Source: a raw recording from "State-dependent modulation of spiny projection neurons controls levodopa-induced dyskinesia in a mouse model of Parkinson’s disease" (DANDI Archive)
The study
The authors evoke acetylcholine release in acute sagittal slices of dorsolateral striatum from unlesioned, 6-OHDA-lesioned and lesioned, levodopa-treated mice, and ask how these states affect release and its control by dopamine D2 receptors.

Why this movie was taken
It is one of many such recordings, not chosen for its content. The slice is from a male wild-type C57BL/6J mouse with a one-sided 6-OHDA lesion and no levodopa. Virally expressed GRAB-ACh3.0 brightens with extracellular acetylcholine (two-photon, 920 nm). Four columns are separate trials at one site (the field can shift): no drug, 50 nM dopamine, 10 µM quinpirole (D2 agonist), 10 µM sulpiride (D2 antagonist); columns 2 to 4 were filmed 16, 26 and 37 min after column 1, washout not stated. Top: smoothed fluorescence. Bottom: smoothed dF/F against each trial's pre-stimulus mean, -10% (black) to +51% (white), background not subtracted. One 1 ms, 0.3 mA pulse at 2.9 s, electrode about 200 µm away, out of view. 41 frames, 0 to 7.986 s; 0.173 µm pixels. Each frame is scanned line by line over 0.2 s, so a straight band just after the pulse can be scan timing. No motion or bleaching correction.

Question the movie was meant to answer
Does sensor fluorescence change after the single pulse, when and where, and does this differ between bath conditions?

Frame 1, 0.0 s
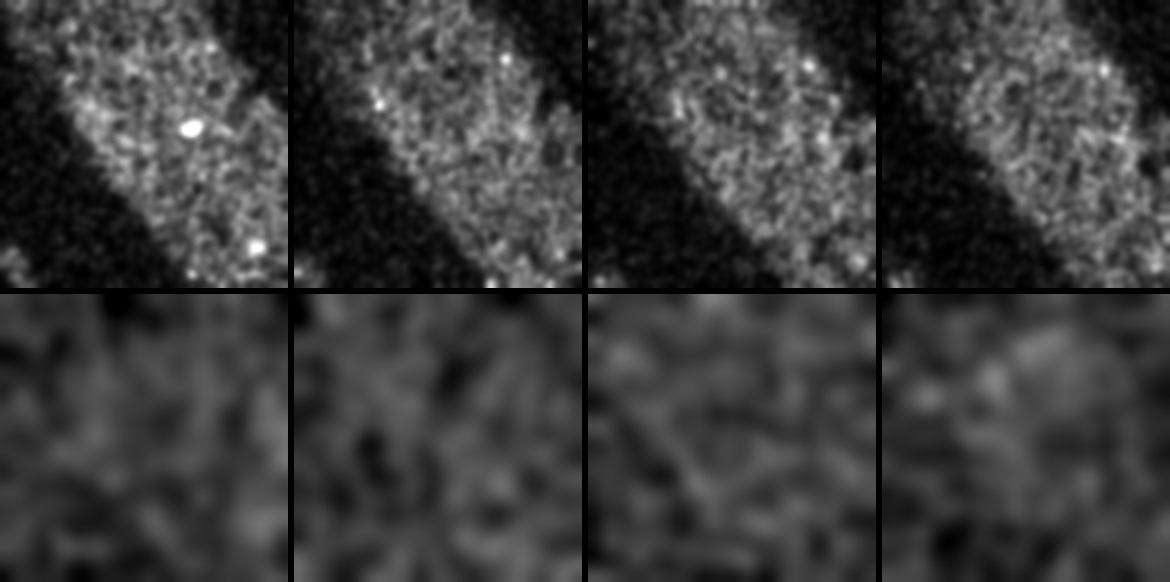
The acetylcholine system of this striatal slice is at rest, before the pulse. Cholinergic interneurons are only 1-2% of striatal neurons, but other work shows that they pace spontaneously and that their dense axons release acetylcholine throughout the neuropil, where acetylcholinesterase quickly destroys it. Dopamine normally restrains them through Gi-coupled D2 receptors, which slow firing and reduce release. 6-OHDA kills dopamine axons, so if this is the lesioned side, little endogenous dopamine should remain to provide that brake. The single pulse will test evoked release; dopamine and quinpirole ask whether D2 receptors can still suppress it, and sulpiride whether any residual D2 tone does.

GRAB-ACh3.0, built on a muscarinic receptor scaffold, sits in cell membranes and fills a broad strip of finely textured neuropil. The dark zones on either side lack sensor and are probably myelinated axon bundles, while small dark gaps within the strip may be unlabelled processes or cell bodies. A few intense puncta, the brightest seen only without drug, may be sensor aggregates or autofluorescence rather than release sites.

Resting glow does not measure acetylcholine, since expression also sets it. dF/F is low and patchy in all four conditions; the slightly raised patch in the sulpiride neuropil is too weak, in one frame, to call spontaneous release.

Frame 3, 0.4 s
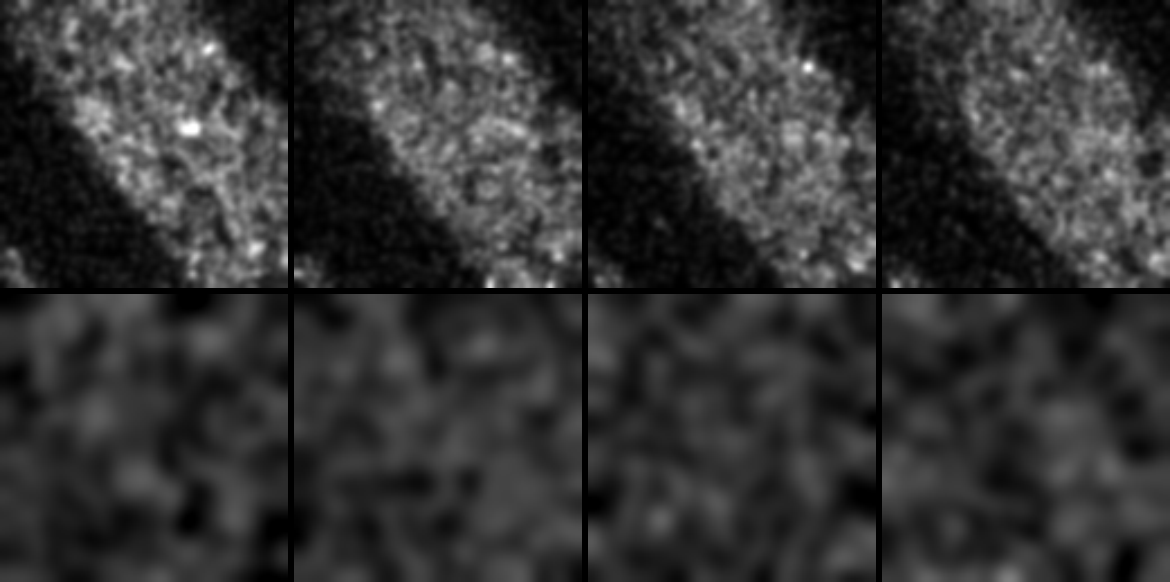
The acetylcholine system remains at rest, with no release event visible in any of the four conditions. The weakly raised patch in the sulpiride neuropil breaks up and is gone by 0.4 s, leaving low mottling like that of the other trials, so it gives no evidence of spontaneous release or unmasked D2 tone. dF/F is slightly lower overall than in the first frame in all four trials. A dip shared across drugs is more likely early bleaching or settling of the sensor under the laser than falling acetylcholine.

This quiet does not mean that the cholinergic interneurons are silent. Their tonic firing, if preserved here, would probably supply small, scattered releases that cholinesterase clears and that 0.2 s frames blur into the baseline. The brightest punctum in the no-drug trial stays in place without a spreading halo, which fits an aggregate or autofluorescence better than a release site.

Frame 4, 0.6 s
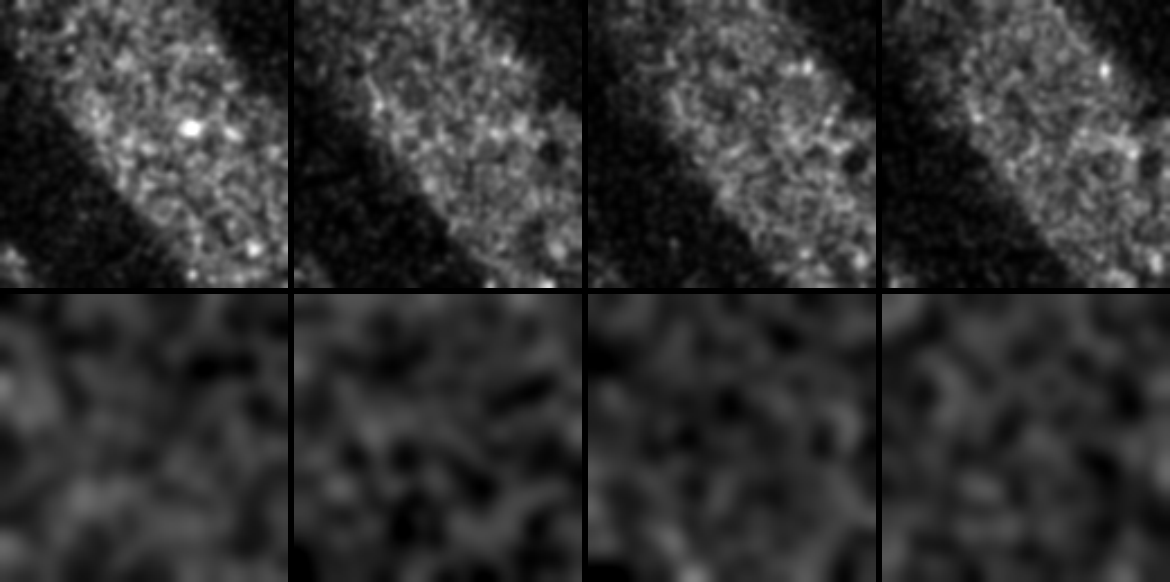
The acetylcholine system is still at rest in all four conditions, with no release visible before the pulse. The faint dF/F patches have rearranged since 0.4 s without growing or spreading from a source. Several of the raised ones, at the lower left without drug and at the bottom edge in quinpirole, lie over the sensor-poor zones that are probably axon bundles. With so little GRAB-ACh3.0 there, a few extra photons make a large fractional change, so these patches are better read as detection noise than as acetylcholine.

A small, round, sensor-free gap near one edge of the neuropil is distinct in the dopamine, quinpirole and sulpiride trials. Its persistence suggests real tissue structure, probably an unlabelled cell body, a large process or a small axon bundle. Any effect of the D2 drugs on tonic release cannot be judged here, because each trial is normalised to its own baseline.

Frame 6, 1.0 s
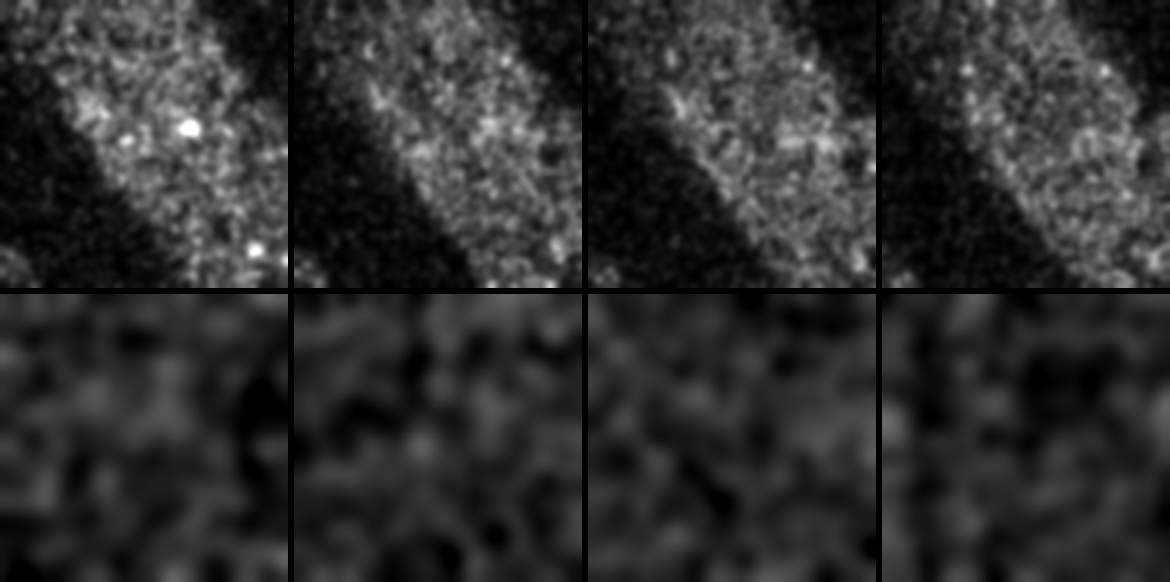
The acetylcholine system stays at rest through 1.0 s, with no sustained or spreading release in any condition. The nearest candidate is a small dF/F spot in the neuropil under quinpirole at 0.8 s, absent at 0.6 s and gone by 1.0 s. A spontaneous release from one varicosity could be this local. However, at about 19% the spot is no taller than the patch that flickered over the sensor-poor zone in the same trial at 0.6 s, where GRAB-ACh3.0 could report almost nothing. It is better read as noise, although a very brief release cannot be excluded, and it says nothing about whether quinpirole is restraining the interneurons.

The deepest new dip, without drug at 1.0 s, lies along the neuropil's edge, where sensor is sparse. Noise or slight tissue movement explains it more easily than local loss of acetylcholine.

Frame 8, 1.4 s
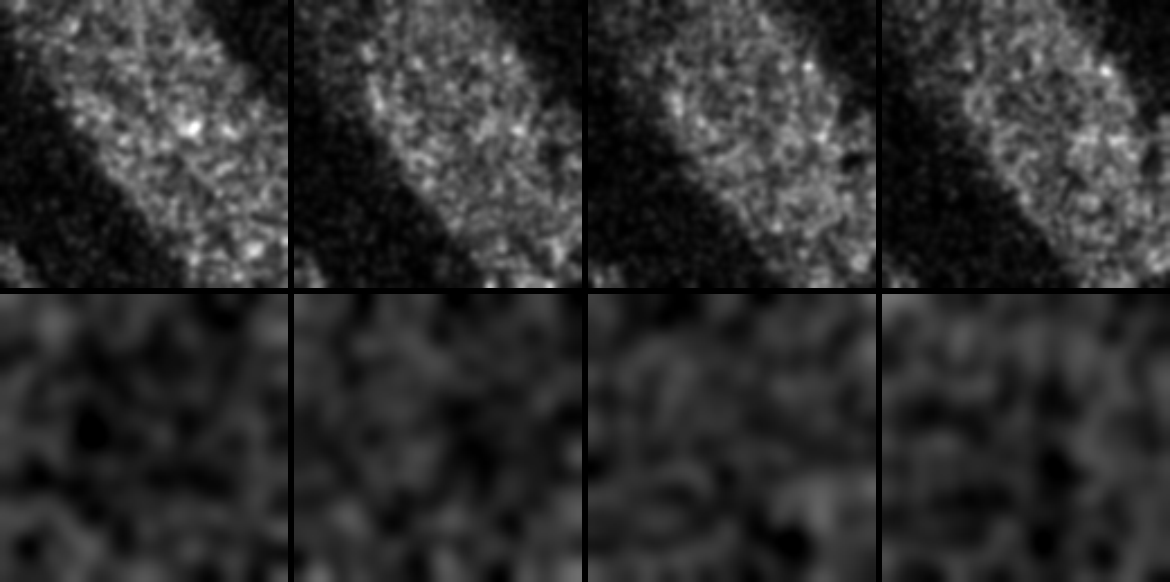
The acetylcholine system is still at rest, with no release before the pulse in any of the four conditions. The clearest new candidate is a raised dF/F patch in the lower neuropil under quinpirole. It is absent at 1.2 s and weak, and it sits beside a dip. Cholinergic varicosities releasing locally should add signal without removing it next door, so noise or slight tissue movement is the likelier cause, although one frame cannot settle it.

Without drug, the brightest punctum holds through 1.2 s and is clearly dimmer at 1.4 s, while a smaller neighbour has become hard to distinguish. The surrounding neuropil shows no matching fall, so this is not a general drop in acetylcholine. The puncta, probably aggregates or autofluorescent bodies, may have moved slightly out of the focal plane, and photon noise may add to the change. Small shifts of this kind could also explain the dips along the neuropil's edge.

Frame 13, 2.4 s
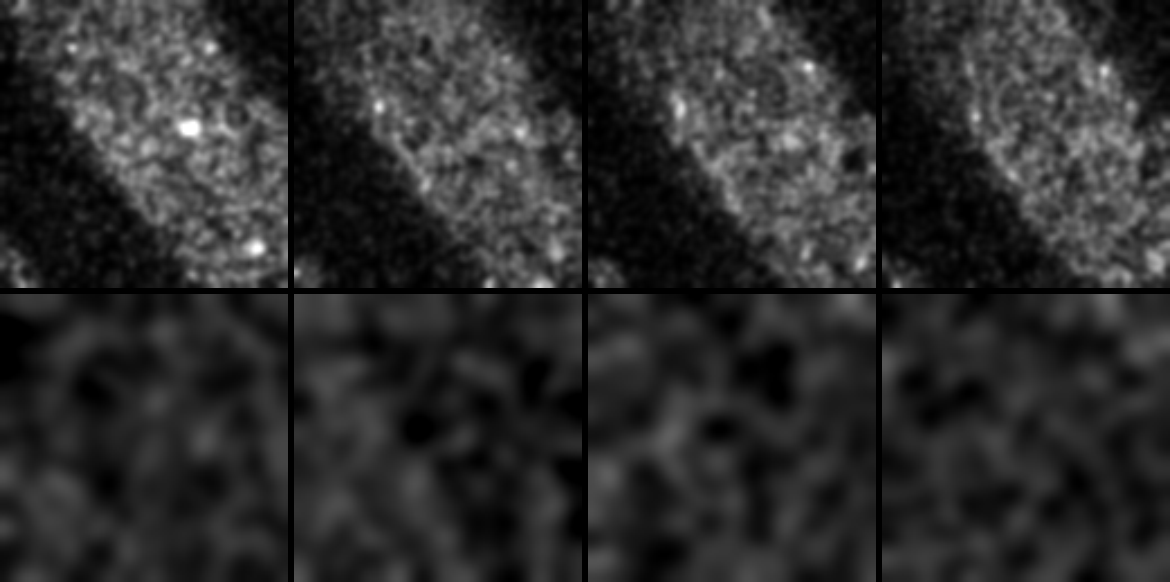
The acetylcholine system remains at rest through 2.4 s in all four conditions, half a second before the pulse. The strongest candidate so far appears without drug at 1.6 s as two raised dF/F patches, both gone by 1.8 s. One overlaps the brightest punctum as it regains its brightness, and the other lies at the sensor-poor edge of the neuropil, where the same photon noise makes larger fractional changes. A brief spontaneous release cannot be excluded, but the neuropil as a whole does not rise with them, so refocusing or noise fits better.

The punctum then stays bright through 2.4 s without a lasting halo in the neuropil. Its recovery argues against bleaching as the cause of the 1.4 s dimming and supports a stable aggregate or autofluorescent body.

In all four trials the neuropil lost about 6-8% of its signal over the first 0.6 s, as expected of early bleaching or settling of the sensor rather than of falling acetylcholine in every bath. From about 0.8 s each baseline is flat apart from small fluctuations of a few per cent. A release evoked by the pulse should stand out by covering more neuropil and lasting across frames.

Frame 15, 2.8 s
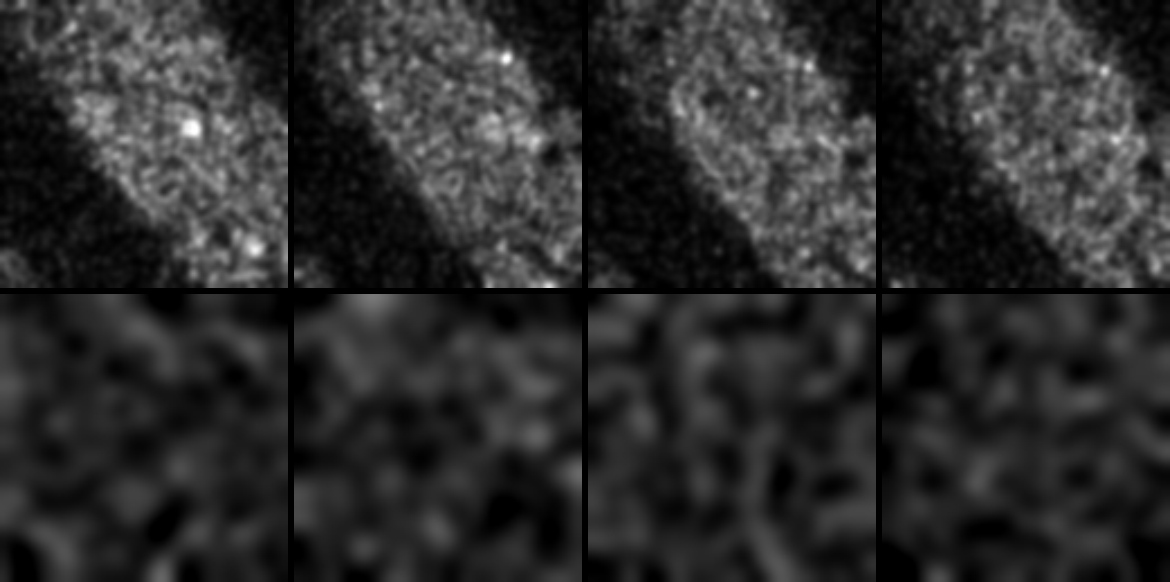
The acetylcholine system shows no recognisable evoked release by 2.8 s in any condition. This frame should straddle the pulse: the scan sweeps across the strip toward the side with the round gap, so that half was probably read after 2.9 s. No broad rise fills that half of the neuropil, even without drug or under sulpiride. This does not show failed release, because transmitter must spread and GRAB-ACh3.0 needs time to bind it and brighten, and a rise in the last lines could still be hidden in noise.

Under dopamine, raised patches appear at the top of the neuropil and beside the round gap, where small puncta also brighten. The upper patch was probably scanned before the pulse, so noise or slight refocusing explains it better than evoked release. Under quinpirole, a thin raised line runs through the lower neuropil near its edge. It could be local release onto a sensor-bearing process, but a slight tissue shift or noise is likelier; the next frames should tell.

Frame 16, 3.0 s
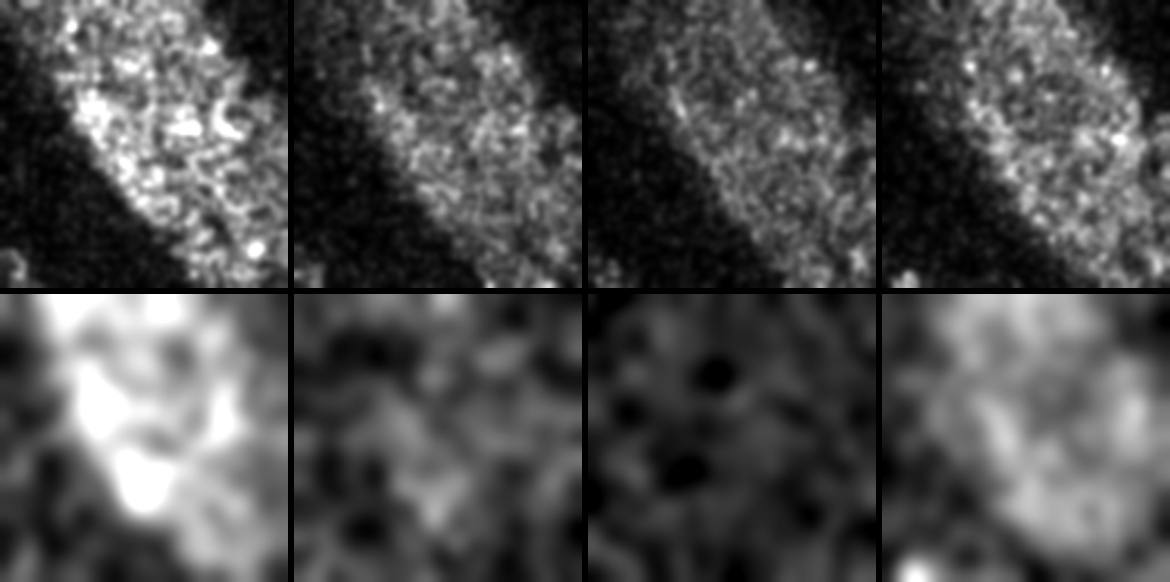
The pulse has released acetylcholine across the neuropil without drug, and the response differs sharply between baths. Without drug, GRAB-ACh3.0 brightens through the whole strip by 3.0 s, by about 37% on average. Such a broad rise within one frame suggests that many varicosities fired almost together, probably because the pulse excited cholinergic axons and calcium entry triggered vesicle fusion. In other slices, recruitment of cholinergic neuropil fell off over about 200 µm from the electrode [PMC10611775], roughly the distance here. The rise is near 50% in the neuropil scanned first and about 20% at the side scanned last, so much of that gradient is probably decay during the scan rather than uneven release.

Dopamine leaves a smaller but clear rise, about 10% on average, and quinpirole none. This fits D2 receptors still suppressing release, probably through Gi-coupled inhibition of calcium channels at cholinergic terminals. The quinpirole line seen at 2.8 s has vanished, favouring noise or movement.

Sulpiride shows a broad rise of about 24%, two-thirds of that without drug. Release is therefore possible again, probably because D2 receptors are blocked, but rundown, residual agonist or a shifted field could limit it. There is no sign of strong residual D2 tone being unmasked.

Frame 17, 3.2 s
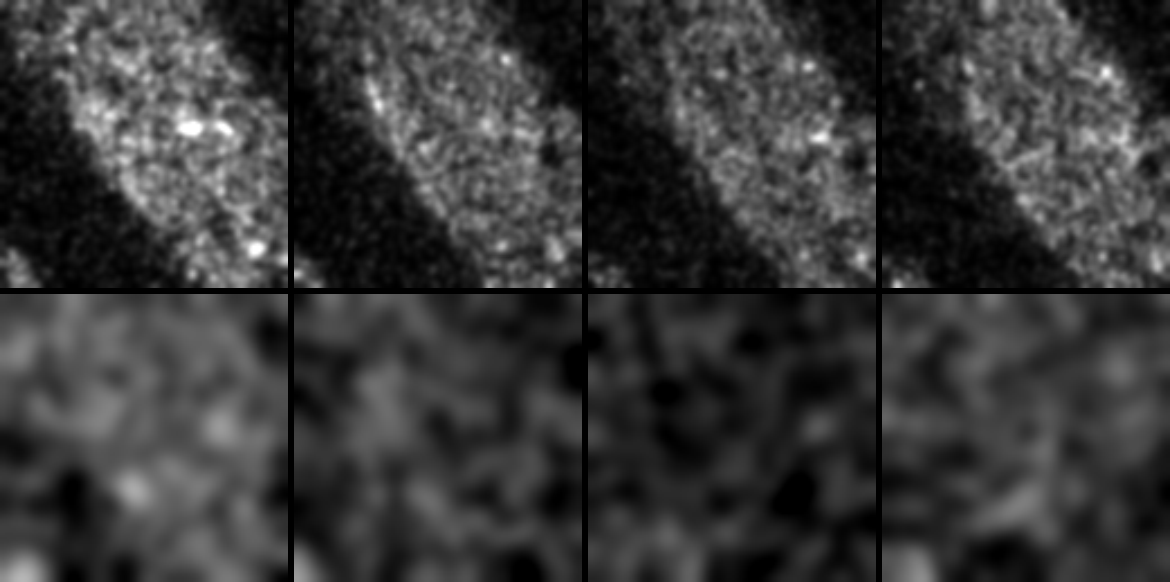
Acetylcholine release has largely ended and the transmitter is being cleared. Without drug, GRAB-ACh3.0 falls from about 37% to 13% across the neuropil, and under sulpiride the smaller response fades from about 24% to 5%. A whole-strip fall within about 0.2 s suggests one brief, synchronous burst rather than continued release, with transmitter diffusing away and being destroyed by cholinesterase while the sensor unbinds. In other striatal slices, inhibiting cholinesterase prolonged such GRAB-ACh3.0 signals without raising the single-pulse peak in dorsolateral striatum [PMC13449880], so the enzyme probably helps set this decay.

D2 activation appears to reduce release rather than delay it: under quinpirole no later rise emerges, and under dopamine the small response has fallen to about 4%, in parallel with the other baths. This drug dependence also argues against a tissue jolt or stimulus artefact as the source of the 3.0 s flash.

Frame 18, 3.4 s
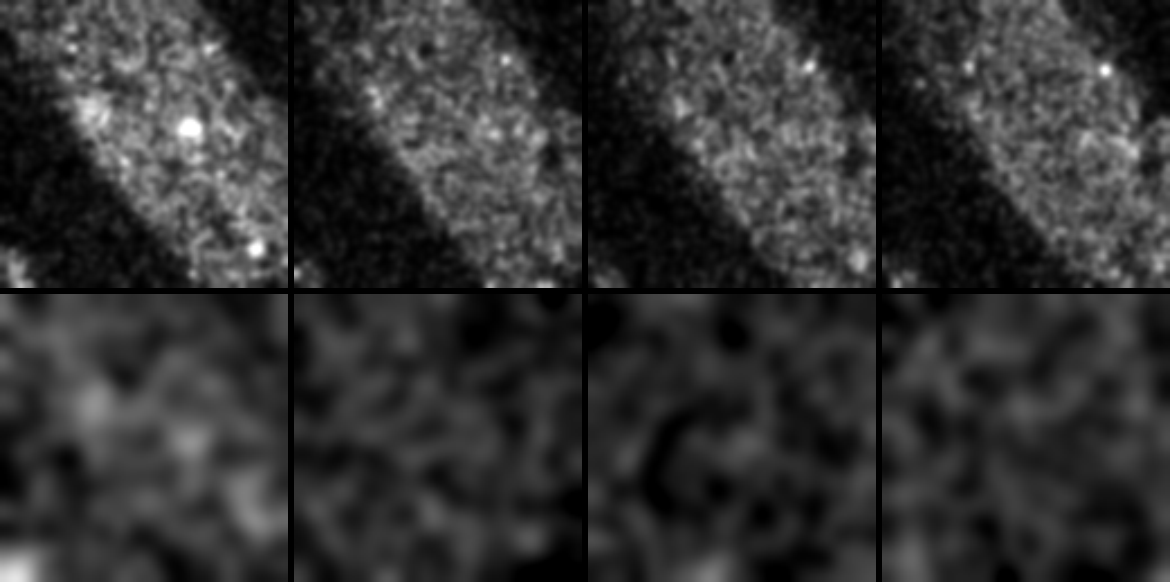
Acetylcholine clearance is well advanced. Without drug, GRAB-ACh3.0 falls a little further, to about 8%, leaving a broken elevation in the central and lower neuropil. This drop is much smaller than the one from 3.0 to 3.2 s, so the decay is slowing, as expected if diffusion and cholinesterase remove most of the transmitter early and the remaining signal reflects slow sensor unbinding or a little residual acetylcholine. One raised patch at the neuropil's edge persists from 3.2 s, but others have shifted, so they do not mark fixed release sites. A small sensor-bearing fragment across the dark zone is brighter at 3.4 s than at 3.2 s; acetylcholine may linger there, but so small an area is noisy.

Under sulpiride the neuropil is back to baseline mottling. Its response started smaller and faded at a similar early pace, so reaching noise sooner need not mean faster clearance. Dopamine and quinpirole show no delayed release, which supports suppression rather than postponement. The dark crescent in the quinpirole trial follows the neuropil's edge and is probably slight movement or noise, not a local loss of acetylcholine.

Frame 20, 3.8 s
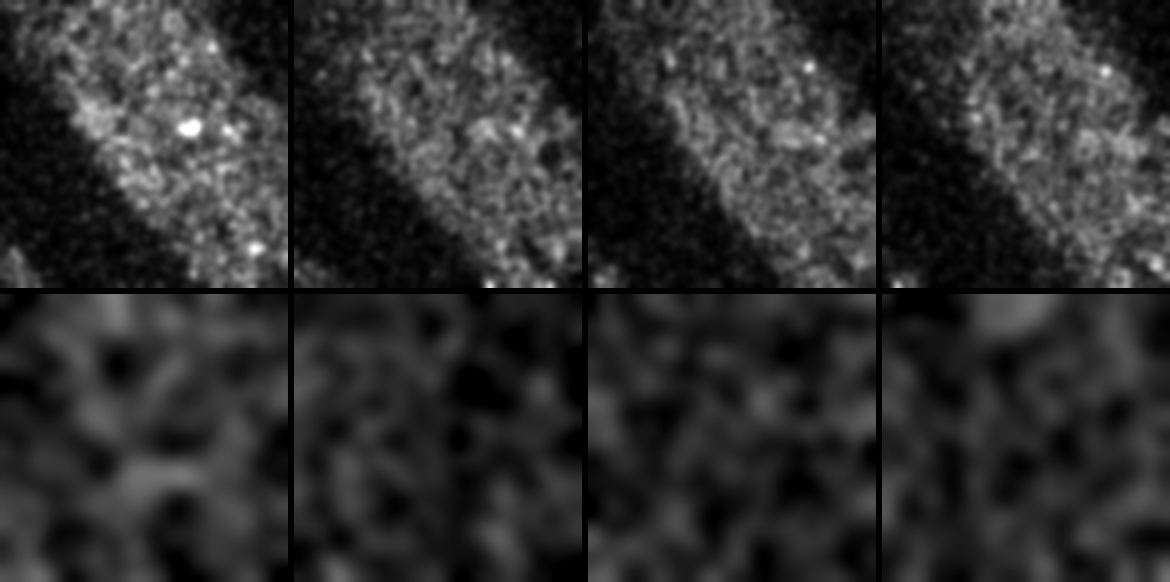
The acetylcholine system is returning to rest, with only a trace of the evoked response left without drug. There, GRAB-ACh3.0 still looks slightly raised across parts of the neuropil at 3.8 s, which fits a slow tail of sensor unbinding or a little acetylcholine not yet destroyed by cholinesterase. The raised areas do not hold their place: a narrow band running parallel to the neuropil's edge at 3.6 s has broken up by 3.8 s, when a different patch stands out at the lower edge. They are therefore more likely noise or slight movement than lasting release sites.

Dopamine and quinpirole still show no late release, so D2 suppression outlasts any plausible delay from a single pulse. Under sulpiride, a patch appears at the top of the neuropil at 3.8 s, but elsewhere the signal is at baseline. A local spontaneous release is possible, but one frame cannot separate it from noise, and it is not evidence of a second, unrestrained wave of release.

